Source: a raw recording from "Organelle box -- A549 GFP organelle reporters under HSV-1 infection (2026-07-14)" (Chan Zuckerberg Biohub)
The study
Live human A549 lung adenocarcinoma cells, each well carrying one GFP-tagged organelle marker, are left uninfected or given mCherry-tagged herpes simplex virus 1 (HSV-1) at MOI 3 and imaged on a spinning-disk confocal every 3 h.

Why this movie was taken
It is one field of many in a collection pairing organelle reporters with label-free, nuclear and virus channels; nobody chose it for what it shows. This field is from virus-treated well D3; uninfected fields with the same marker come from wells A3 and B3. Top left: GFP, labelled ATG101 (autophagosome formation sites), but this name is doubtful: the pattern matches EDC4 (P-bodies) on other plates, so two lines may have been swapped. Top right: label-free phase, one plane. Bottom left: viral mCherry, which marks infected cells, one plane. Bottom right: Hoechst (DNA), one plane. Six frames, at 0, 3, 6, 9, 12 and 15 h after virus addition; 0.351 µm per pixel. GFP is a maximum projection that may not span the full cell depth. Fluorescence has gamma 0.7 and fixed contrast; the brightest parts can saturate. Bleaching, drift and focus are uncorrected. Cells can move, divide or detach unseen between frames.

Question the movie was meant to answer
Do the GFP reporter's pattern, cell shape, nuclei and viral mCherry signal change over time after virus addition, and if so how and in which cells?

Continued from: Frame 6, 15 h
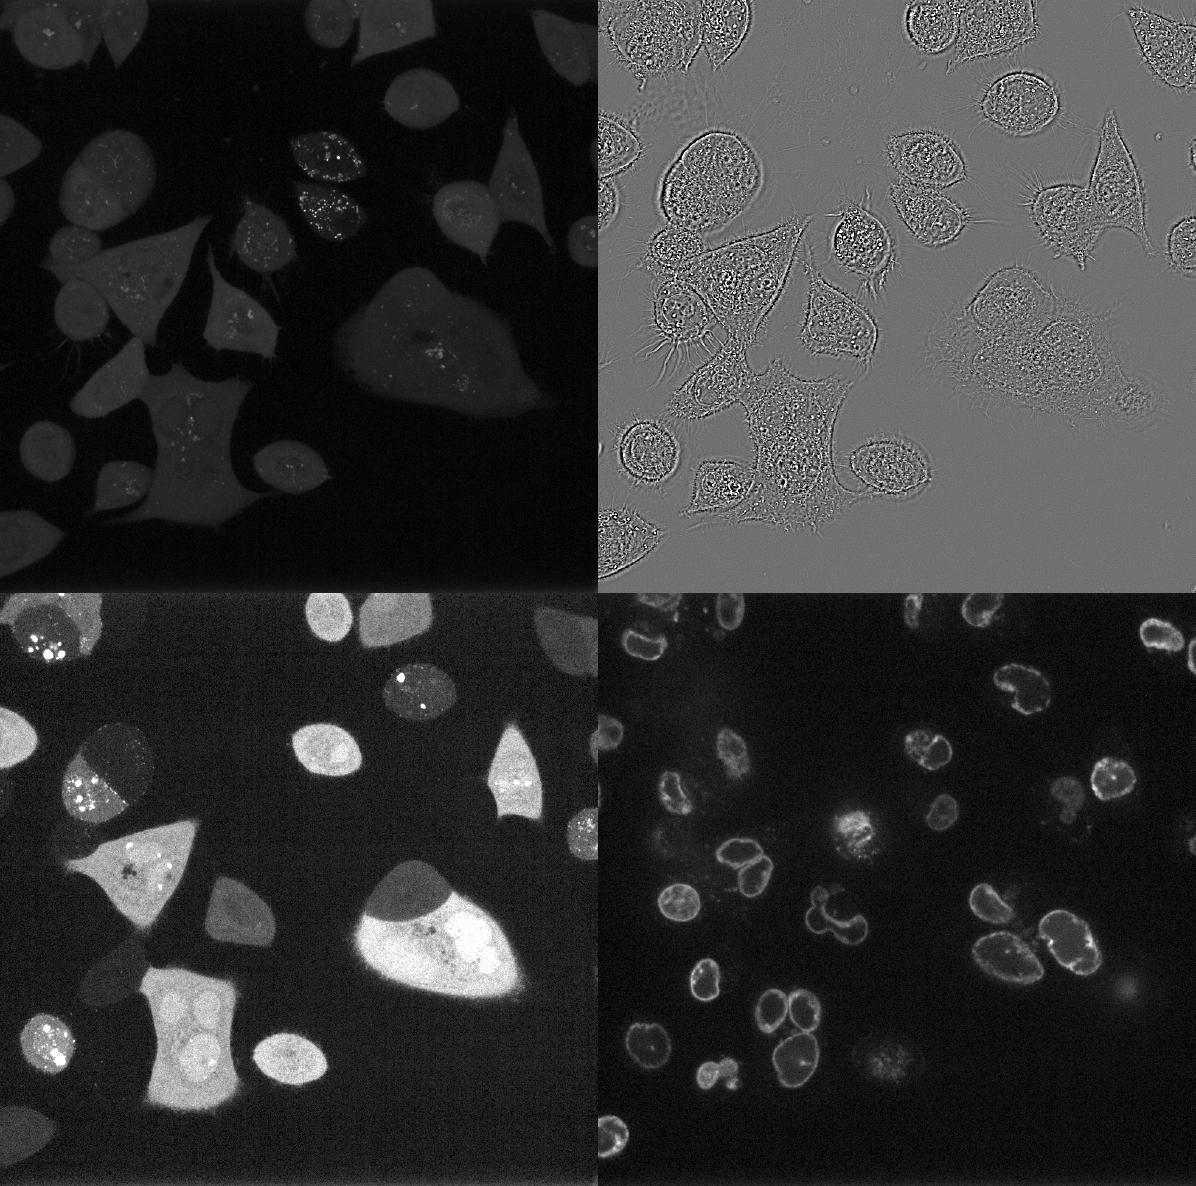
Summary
HSV-1 converts these A549 cells into virus factories: its genome is expressed and copied in the nucleus, while its proteins alter chromatin, adhesion and membranes. At 0 h, cells are spread, with mostly textured nuclei and no viral mCherry. By 3 h many begin to retract, still without mCherry. At 6 h about seven cells turn positive, two with nuclear puncta, and chromatin begins moving to the nuclear rim, probably displaced by replication compartments. From 9 to 15 h more cells join, the earliest brighten, and fine viral puncta enlarge, multiply or merge. Nuclear hollowing sometimes precedes strong mCherry and sometimes follows it. Two multinucleate bodies appear, probably through fusion at 3 to 6 h and 6 to 9 h. Cells become compact with retraction fibres, yet most stay attached. The diffuse reporter dims, and puncta gather beside nuclei in some cells. About five cells stay mCherry-negative, one of which is probably dying by 15 h.

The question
With the uninfected wells, the movie answers most of this. Viral mCherry rises unevenly, from none at 0 and 3 h to about four fifths of the imaged nuclei at 15 h, and nuclei hollow alongside it from 6 h. Three uninfected fields show neither. Cell cover falls from 65% to 29% of the field while uninfected cover rises to about 86%, and two more virus-treated fields also retract. Retraction is therefore tied to virus treatment, although it starts before detectable mCherry and includes negative cells. Reduced integrin-adhesion proteins through vhs, reported in fibroblasts [PMC7925104], could contribute. The early drop in small puncta is not viral: uninfected cells show it at least as strongly. What differs after virus is a 45% fall in reporter brightness and perinuclear threads or clusters at 9 to 15 h. The marker's doubtful identity and limited projection depth leave their meaning open.

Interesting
1. Infected cells fall into punctate and diffuse mCherry classes, also seen in two other virus-treated fields, and some diffuse cells become very bright without large foci. They may differ in assembly stage, the tagged protein may aggregate in some cells, as tagged VP26 can [PMC3432071], or the stock may be mixed. I am confident of the patterns, not the cause. Identify the tagged protein, plaque-purify the stock and co-stain capsids and replication compartments.

2. Two multinucleate bodies probably arose by fusion. In the first, a sharp step in reporter brightness between two cells vanished as both nuclei came to share one cytoplasm; in the second, neither partner had visible mCherry beforehand. Sharp mCherry boundaries persist between other touching cells. Viral glycoproteins on cell surfaces can fuse cells [PMC8472851], and some strains do so with incoming virions alone [PMC1779275]. Confidence is fairly high for the first and moderate for the second, because 3 h gaps hide the events. Mix differently labelled cells, image every few minutes, and block gB or sequence gB and gK.

3. The reporter forms perinuclear threads, strings or clumps in multinucleate cells and in some ordinary infected ones. Puncta could be moving along microtubules toward a reorganised centre, but threads are unusual for P-bodies. Similar clusters occur in another virus-treated well, whereas uninfected fields mostly show scattered puncta. Confidence is moderate for the clustering and low for the mechanism. Verify the line with EDC4 and ATG101 antibodies, stain microtubules and Golgi, and compare nocodazole-treated cells.

